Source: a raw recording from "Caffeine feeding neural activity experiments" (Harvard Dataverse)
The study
Starved, tethered adult female Drosophila expressing GCaMP6f and tdTomato in all neurons were imaged in 4-min trials before, during and after drinking sucrose alone (one fly) or sucrose with low (one fly) or high (three flies) caffeine, to examine neural activity and behaviour.

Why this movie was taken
Unfed baseline, starting 20 min before this fly's feeding trial; pre-feeding trials serve as controls. The fly was starved 21-23 h and stands on an air-supported ball; no feeding occurs here. Top left: two-photon cross-section of the cervical connective (axons between brain and nerve cord), dorsal up (inferred), 0.48 µm/px across; green GCaMP6f (calcium), magenta tdTomato (anatomy), not motion-corrected. The paired giant fibres lie at the dorsal midline. Top right: GCaMP dF/F from a motion-corrected stack: black 0 or less, blue 40%, red 100%, orange 200%, yellow 300%, white 400% or more. F0 comes from this trial's dim frames; residual motion can mimic signal, mainly at edges. Bottom: synchronised side camera, head right, scale unknown. 243 frames, 0.986 s each, 0-239.5 s; each averages 16 scans, and camera images over the same bins, so fast events and steps blur.

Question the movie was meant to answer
What calcium activity occurs in the connective before feeding, where and when, and how does it relate to the fly's visible behaviour?

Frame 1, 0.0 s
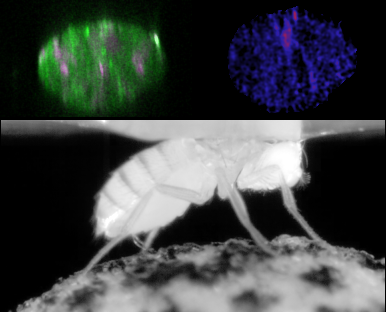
The cervical connective is the fly's neck cable: descending axons carry brain commands to the leg, wing and abdominal motor circuits of the ventral nerve cord, and ascending axons return reports of movement and body state. Here it is cut optically across, so each profile is an axon or a bundle of them. Spikes open voltage-gated calcium channels, and GCaMP6f brightens as calcium enters, far more slowly than the spikes themselves; tdTomato, insensitive to calcium, marks the anatomy. This trial asks which axons are active, and during which behaviours, in a starved fly that has not yet tasted sugar or caffeine. Hunger in flies is known from other work to promote locomotion and foraging, so spontaneous bouts of walking would not be surprising.

At the start the fly is standing quietly: its visible legs are planted on the ball and sharply outlined despite averaging over about a second, and its proboscis is retracted. The connective is correspondingly quiet, with dF/F low and grainy over most of the section. One small group of fibres near the dorsal midline is modestly raised, averaging about 45% with a core near 70-80%. It lies close to where the giant fibres run, but a single frame cannot identify these axons or exclude residual motion.

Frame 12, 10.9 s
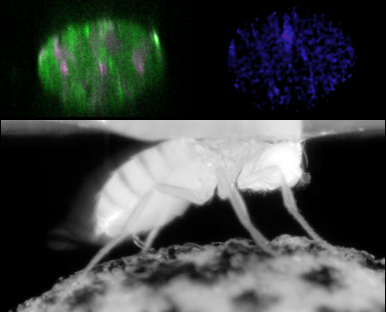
The fly keeps standing, and activity in its connective slowly settles. The dorsal midline fibres stay the strongest dF/F feature throughout, so this is a sustained signal, not single-frame noise, but they fade from an average near 47% to about 34% by 10.9 s. A thin ventral strand off the midline fades too, by about half. GCaMP6f typically decays within about a second, so a decline lasting ten seconds requires continuing firing that wanes, perhaps after activity before the trial. The fading of the general dF/F is a different matter: tdTomato dims across the section over the same seconds, so bleaching or slow focal drift explains most of it, while the midline fibres lose more GCaMP than tdTomato.

In the last bin the abdomen briefly extends backward: a faint second outline trails behind its sharp resting shape, while the legs stay planted. The faintness means the excursion filled only a small part of the second. No fibre group brightens with it, so the abdominal motor command may be too brief or carried by too few axons to register, may be generated locally in the nerve cord, or may produce a calcium rise only after this bin.

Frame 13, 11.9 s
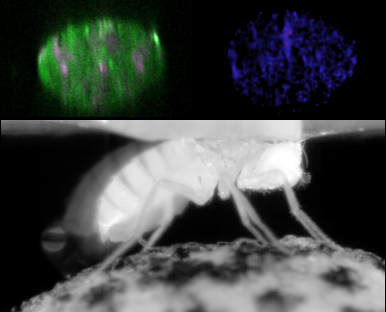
The fly now recruits its legs as well as its abdomen. The abdomen's extended outline is much more solid than a second ago but still overlies the resting outline, so it spent time in both positions. At its tip sits a smooth, round body crossed by bright and dark bands, as a clear drop acting as a lens would show, and a faint arc sweeps from it down toward the ball. A droplet of excreta being pressed out and lowered is therefore likelier than everted terminal segments, though averaging leaves some doubt.

The legs show doubled outlines, and the ball's surface has shifted headward with the feet. That suggests a postural adjustment in which the legs push the ball slightly forward, with no sign yet of sustained stepping.

In the connective, the dorsal midline signal barely changes from a second ago. Descending drive or ascending leg and abdominal feedback could be present below the grain, and body movement would blur it. The abdominal action probably relies largely on nerve cord circuits.

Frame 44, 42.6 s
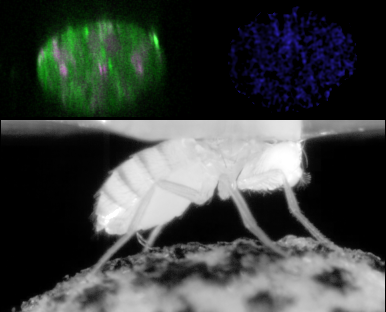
The fly ends its abdominal and leg movement within five seconds, letting the ball slip back slightly, and then stands still with its proboscis retracted for the rest of the interval. By 16.8 s the abdomen has a single sharp outline, slightly more extended than its earlier resting shape, and the middle leg holds the more headward of its two earlier positions. The round body at the abdominal tip is already gone at 12.9 s, as expected if a droplet was released. Holding this stance probably takes steady leg motor output and local reflexes within the nerve cord, with little change in traffic through the neck.

The connective falls toward its trial baseline. The dorsal midline fibres lift slightly at 12.9 s, to about 40%, but so does the rest of the section, so this need not be a response to the movement. They still hold a core near 65% at 16.8 s, then fade to about 20% by 42.6 s. They were raised before the movement and fade through stillness, so they do not simply track it; waning arousal-related firing is one guess. Raw GCaMP and tdTomato both dim across the section, so bleaching or focal drift contributes to the general decline.

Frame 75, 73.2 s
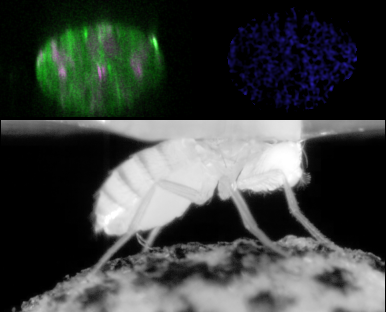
The starved fly makes two brief proboscis extensions with no food present, while its legs and abdomen hold their stance. A blunt, rounded tip shows just below the head at 58.4 s, and a fuller but still faint one at 63.3 s, each gone within about two seconds; their faintness or shortness suggests the proboscis was out for only part of each bin. A far-side foreleg swing could look similar, but the planted legs, unmoved ball and rounded labellum-like tip make the proboscis likelier. Its motor neurons lie in the subesophageal zone, in the head (PMC5315463), so the command need not cross the neck.

The connective fits that: no fibre group brightens distinctly with either extension, though a short signal in a few axons could be missed. A slightly fuller dF/F across the whole section at about 55-65 s is accompanied by brighter tdTomato, so it reflects focus rather than firing, and the section drifts ventrally by about a micrometre over the interval. The dorsal midline fibres lose nearly all their remaining excess by 73.2 s, leaving the section near F0, so quiet standing needs little change in neck traffic detectable here.

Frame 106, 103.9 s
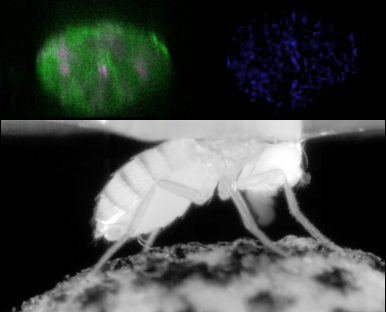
The fly extends its proboscis again and again with no food present, and a regular train now begins. Short, partial extensions at 80.2-81.2 and 96.0-97.0 s, like those before, give way to full ones at 101.9 and 103.9 s, with complete retraction in the bin between. The broad, rounded tip is clearly the labellum, and the visible legs and abdomen stay still. The muscles and motor neurons lie in the head, so the rhythm is probably generated there.

The connective shows a candidate response. When the proboscis is retracted at 102.9 s and the section is sharp, one narrow profile at the midline, about midway between dorsal and ventral, rises to dF/F near 25% with a core near 45%. Its raw GCaMP is about 30% brighter than before the train, while its tdTomato is unchanged, so calcium entry explains it better than movement. These axons could bring a report of the extensions or arousal from the nerve cord, or carry a command down.

During each full extension the connective shifts sideways by more than a micrometre and smears, even in tdTomato, so the patchy dF/F at 103.9 s is poor evidence of firing. A slower dorsal slide of about 2 µm at 91-95 s comes before the train.

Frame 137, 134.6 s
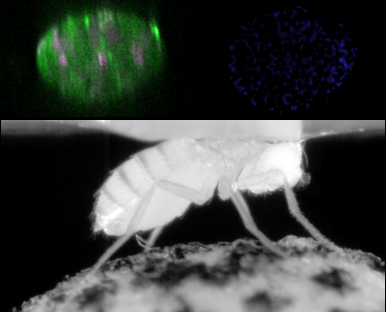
The fly is running a rhythmic proboscis program. From 101.9 to 121.7 s it makes eleven full extensions, one about every 2.0 s and each followed by retraction, then less regular ones at 124.7 and 127.7 s and a last slight one at 132.6 s. Its legs have not moved since about 16 s. Hunger could lower the threshold for such movements, but regular extension trains at about 1.5 s intervals also occur in resting and sleeping tethered flies, as well as waking ones (PMC10881036), so quiescence is as good an explanation.

Each extension shifts the connective ventrally by about a micrometre and sideways by slightly more, smearing its fibres; with retraction it sharpens. In these sharp bins the mid-depth midline profile stands out alone. Its GCaMP is 40-45% above the pre-train level at 104.9 and 106.9 s, with tdTomato unchanged, then falls to about 15% by 116.8 s and is lost by 120.7 s, while the extensions continue. That is hard to explain by movement, which repeats throughout. Known ascending axons ramp up over extension trains and plateau by about the seventh (PMC10076225); these peak earlier and adapt, so their identity is open. From about 119 to 127 s the section also slides dorsally by 3-4 µm, which could hide a late signal. By 134.6 s the connective is near F0.

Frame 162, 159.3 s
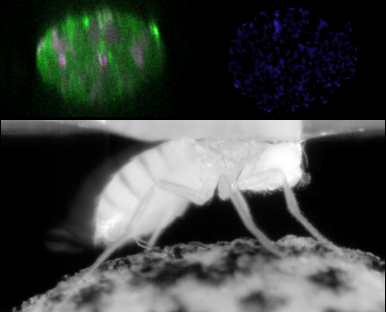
The fly makes a small leg push, stands quietly for about 20 s, then swings its abdomen backward again. At 138.6 s the legs turn the ball tailward within one bin, about two-fifths as far as the headward push at 11.9 s, and the feet and ball then keep this new position. Its proboscis stays retracted. At 159.3 s a faint extended abdomen trails behind the sharper outline, much as at 10.9 s, again tipped by a banded, rounded body. The sharp outline itself now points further down, so abdominal muscles are probably bending the abdomen as well as extending it. The recurring rounded body fits a second droplet of excreta, although terminal segments cannot be excluded.

A small dorsal strand beside a bright GCaMP profile just off the midline has been faintly raised since the leg push. It lifts slightly more at 158.3 s, one bin before the swing, and at 159.3 s reaches a core near 40%, clear of the grain; its tdTomato changes far less than its GCaMP. These axons could carry descending abdominal drive or arousal, or ascending feedback, and a rise before visible movement favours the first two, though one weak bin is thin evidence. Elsewhere the connective stays near F0, so the movement still probably relies largely on nerve cord circuits.

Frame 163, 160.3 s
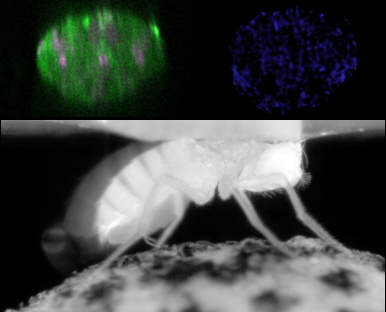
The fly repeats the sequence it made at 10.9-11.9 s: the abdomen swings first, and about a second later the legs join. The extended abdomen and its round, banded tip are now much more solid, but they overlie a sharper, more strongly curled outline, so the abdomen spent time in both postures. A faint trace sweeps from the round body down to the ball, as if a droplet were carried there and set down. The visible feet and the ball's surface have shifted headward together, so the legs probably pushed the ball without stepping. This recurrence suggests a coordinated abdomen-leg program, most likely for defecation, run largely by nerve cord circuits; egg-laying-like probing is less likely but not excluded.

Weak dF/F spreads across the connective, densest at both ventrolateral margins. Ascending leg and abdominal feedback could produce a broad rise like this, but its faintness and edge bias also fit residual motion. The dorsal strand keeps its core near 40%, although the broader signal makes it less conspicuous.

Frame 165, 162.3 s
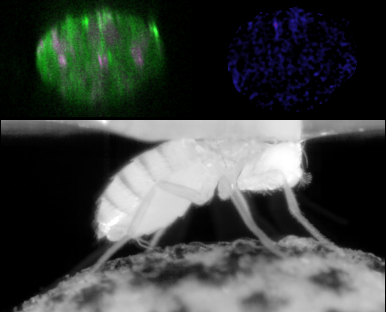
The fly pulls its abdomen back in and its legs become active. By 161.3 s the extended abdomen and banded tip are gone, leaving one curled outline. The planted feet and ball surface shift tailward, partly reversing the earlier headward push, so the legs are probably restoring stance. By 162.3 s faint extra leg outlines appear ahead of the foreleg, beneath the thorax and behind the hind leg, although the planted outlines dominate. Several legs therefore left their stance for a small part of that second, perhaps in a first step or a brief struggle.

Over these bins the dorsal strand just off the midline climbs further, to a core near 60%, and neighbouring dorsal midline fibres rise weakly, while the broad ventrolateral signal peaks at 161.3 s and then thins. The strand's GCaMP is now about 45% above its later resting level with tdTomato up only about 10%, and the section is fairly sharp, so axonal calcium entry is more plausible than it was at 159.3 s. Descending locomotor drive or ascending leg feedback would fit; one-second averaging cannot order them, and residual motion remains possible.

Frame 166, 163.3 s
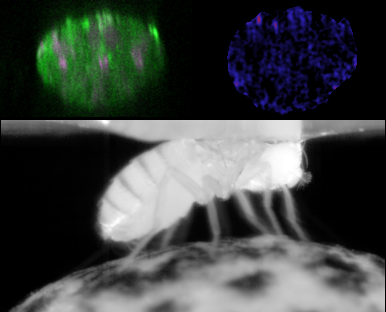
The fly now takes real steps, so the partial leg lifts a second ago look more like the start of walking than a brief struggle. The legs stand in a new, gathered stance, with the hind foot further headward, the middle leg more upright and another leg visible beneath the head. The ball shows a changed, blurred pattern, so the feet have probably turned it within the bin; one-second averaging hides step order and ball direction. The abdomen stays pulled in and the proboscis retracted.

As walking starts, the dorsal strand near the midline keeps its core, at about 65%, a second narrow strand reaches about 75% at the dorsolateral margin on the same side, and weak dF/F spreads across the section. GCaMP rises a few per cent overall while tdTomato does not, so part of this spread is probably calcium. In other work, many ascending axons are active during walking (PMC10076225), so it may combine locomotor commands with leg feedback. The near-midline strand's persistence across bins supports calcium entry. The marginal strand also brightens without its tdTomato, but it and the tiny ventrolateral spots lie where residual motion is likeliest.

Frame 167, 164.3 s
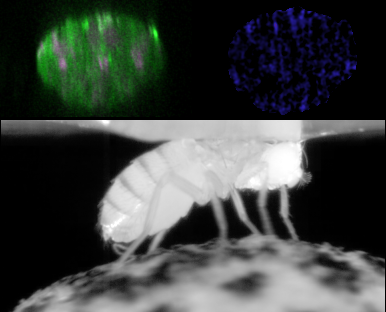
The fly brings its stepping to an end after about two seconds of leg activity, so 163.3 s now looks more like a brief repositioning than the start of sustained walking. The faint extra leg outlines are gone and most legs are sharper, but one foreleg and the ball's texture are still blurred, so the feet are still turning the ball a little. The abdomen stays curled and the proboscis retracted.

Most of the connective quiets as the legs settle: the broad dF/F thins and the marginal strand drops back from about 75% to below 30%. The strand just off the midline does not follow, keeping a core near 50%. GCaMP6f's decay is fast enough for the vanished signals to reflect axonal firing that ended with stepping, whether descending command or ascending leg feedback; the marginal strand appeared in only the one bin with the most leg blur, so residual motion remains a strong alternative there. The strand off the midline must be driven by something that outlasts the steps themselves.

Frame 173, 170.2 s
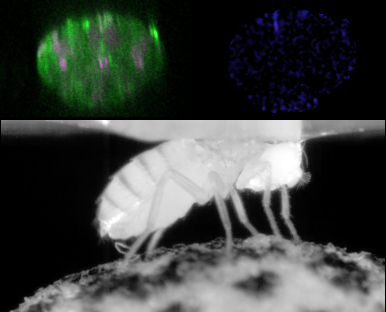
The fly stops moving and holds its new stance. From 165.3 s its legs are sharp, its proboscis stays retracted and its abdomen only eases slightly backward; the ball makes a last small turn and is nearly still by 167.3 s.

Most of the connective follows the legs into quiet, with its weak, widespread dF/F thinning to grain by 166.3 s. The dorsal strand just off the midline does not. It stays raised, with a core of about 50-65%, through 170.2 s, on the flank of a bright GCaMP profile and while the section is sharp. The profile's opposite flank does not dim, as a sideways shift would make it, and tdTomato there is up by less than a tenth. GCaMP6f left over from stepping should have decayed, so these axons probably keep firing, perhaps carrying postural feedback, descending tone or arousal. This weakens both a simple stepping signal and residual motion as explanations.

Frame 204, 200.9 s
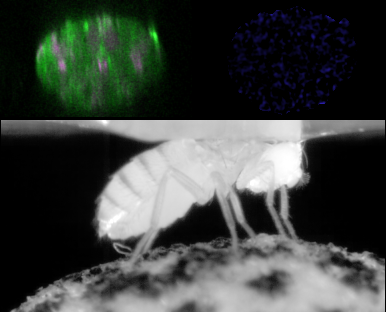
The fly stands without stepping and makes one short proboscis extension, at 183.1 s, when a blunt tip shows just below the head for a single bin. Its legs meanwhile give slowly beneath it. The near-side feet creep headward with the ball's near surface while the far-side middle and forefeet creep tailward, so the ball is turning slightly about a vertical axis. The creep is spread over about 30 s, which fits legs yielding to airflow or a slow drift in postural muscle tone better than a commanded step.

The dorsal strand just off the midline holds its level, with a core of about 50-60%, until about 176 s, then declines through 178-184 s and is in the grain by 185 s; its GCaMP profile is dimmer by 200.9 s. Its axons therefore probably kept firing for nearly 20 s after stepping, then wound down. The decline begins before the proboscis extension, so the extension did not end it. Because the stance largely persists, steady postural feedback now looks less likely than waning arousal or descending tone, though slow tissue drift could contribute. The rest of the connective stays near F0, showing no detectable response to the leg creep or the single extension.

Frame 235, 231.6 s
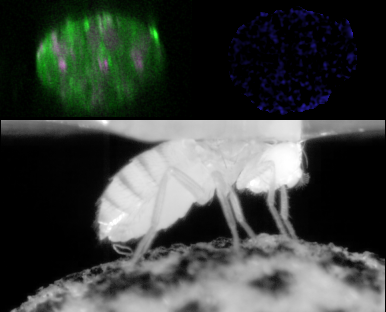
The fly keeps standing quietly for another 30 s, with its proboscis retracted. The leg creep has nearly stopped: the ball's surface almost holds its position, and only the hind legs settle slightly. This fits muscles and joints finding a stable posture under steady tone.

The connective is not mechanically still, however. At about 205, 218 and 229 s it jumps sideways by 1-2 µm for two or three bins, blurring at the first two, and at 206.9 s it also steps dorsally by about 1.5 µm. The proboscis extensions shifted it sideways in a similar way, but here no proboscis, leg or abdominal movement is visible, so neck muscles or the foregut moving inside are a guess.

Activity stays near F0, and the dorsal strand off the midline does not return, so its earlier raised state had ended rather than merely dipped. The bright GCaMP profile at the dorsolateral margin persists with little dF/F, so its brightness reflects mainly baseline calcium, reporter level or fibre packing; steady firing would be absorbed into F0. A weak ventral rim, at most about 40%, appears by 205.9 s and persists patchily with no matching behaviour. These tissue jumps explain an edge signal better than firing, though weak tonic activity cannot be excluded.

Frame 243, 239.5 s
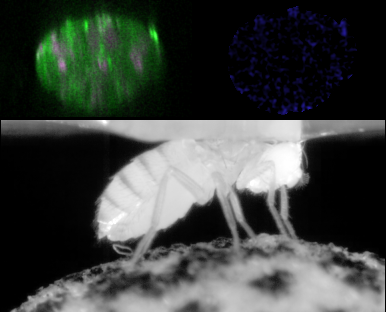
The fly ends the trial standing quietly, with its feet planted, proboscis retracted and abdomen still, and its connective stays near F0. The bright dorsolateral GCaMP profile shows a weak rise in the last few seconds, and a small patch appears at the dorsal midline at 239.5 s. Both lie at the edge and accompany no movement, so residual motion is at least as likely as renewed firing. The ventral rim nearly vanishes at 232.6 s and then returns, again as alignment jitter at an edge would.

Across this unfed baseline, two signals are the clearest candidates for behaviour-linked activity, because GCaMP rose there with little or no change in tdTomato. A mid-depth midline profile brightened as the rhythmic proboscis train began and faded before it ended. A dorsal strand off the midline rose with the second abdominal swing, strengthened around the brief stepping and outlasted it by nearly 20 s. Dorsal midline fibres were raised early, without tracking behaviour consistently. Isolated proboscis extensions and the abdominal swings themselves brought little else that could be resolved, fitting control largely within the head and nerve cord respectively. One trial cannot separate descending commands from ascending feedback.

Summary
The cervical connective carries descending commands from the brain and ascending feedback from the nerve cord. GCaMP6f reports axonal calcium, a slow proxy for spiking.

This starved fly mostly stood still, probably on steady leg motor output and local reflexes, with its connective near F0. Dorsal midline fibres began near 45% dF/F (core 70-80%) and faded by about 73 s. The abdomen swung at 10.9-11.9 s, and the legs then shifted the ball. With no food present, the proboscis extended partially at 58.4, 63.3, 80.2 and 96.0 s, then in a regular train of eleven full extensions about every 2.0 s from 101.9 to 121.7 s, with stragglers to 132.6 s and one more at 183.1 s. Full extensions displaced the connective.

The legs shifted the ball slightly at 138.6 s. The abdominal swing and leg push recurred at 159.3-160.3 s, followed by brief stepping at about 162-164 s. A dorsal strand off the midline rose from about 159 s to a core near 65%, stayed raised while the fly stood, and was lost in the grain by 185 s. Quiet standing continued to 239.5 s.

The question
The movie answers partly. Baseline activity is sparse. A mid-depth midline profile rises as the proboscis train begins: in the sharp bins between extensions its GCaMP is 40-45% up at 104.9-106.9 s, with unchanged tdTomato, and it fades by 120.7 s although extensions continue. The same profile also brightens, more weakly, during a proboscis train in another unfed trial of this fly. A dorsal strand rises with the second abdominal swing (159.3 s), strengthens with stepping (162.3-163.3 s) and outlasts it. Wider dF/F accompanies leg activity (160.3-164.3 s) but is weak and edge-biased; sustained walking in that other trial exceeds 100% in several groups, so two seconds of stepping may simply be too little to show more. Dorsal midline fibres do not track behaviour consistently, and quiet standing shows little (73.2, 239.5 s). One-second bins, tissue shifts and a self-derived F0 leave timing, signal direction, axon identity and tonic firing unresolved.

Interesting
First, the rhythmic proboscis train. Hunger could lower the threshold for feeding movements, but regular trains, about one extension every 1.5 s, also occur in resting, sleeping and waking tethered flies (PMC10881036). Known ascending axons integrate extension number, plateauing by about the seventh (PMC10076225); the midline profile here peaks earlier and fades, so it may be another type. I am confident of the train and fairly confident of the calcium rise, but not of its origin. Comparing fed and starved flies, testing arousal threshold, and imaging sparse ascending or descending lines would help.

Second, the abdomen swings and the legs follow about a second later, twice, both times with a round body at the tip that looks like a liquid drop and a faint sweep toward the ball. This is probably a defecation sequence run by the nerve cord. I am confident of the repeat and moderately confident of the purpose. High-speed video with dyed food, and silencing of abdominal or hindgut motor neurons, would test it.

Third, the dorsal strand stays raised for nearly 20 s after stepping, much longer than GCaMP6f decay. It could carry lingering arousal or descending tone. My confidence is moderate: tdTomato changes little there, but there is only one episode. GCaMP/tdTomato ratios over many walking bouts, then imaging restricted to descending or ascending neurons, would test this.

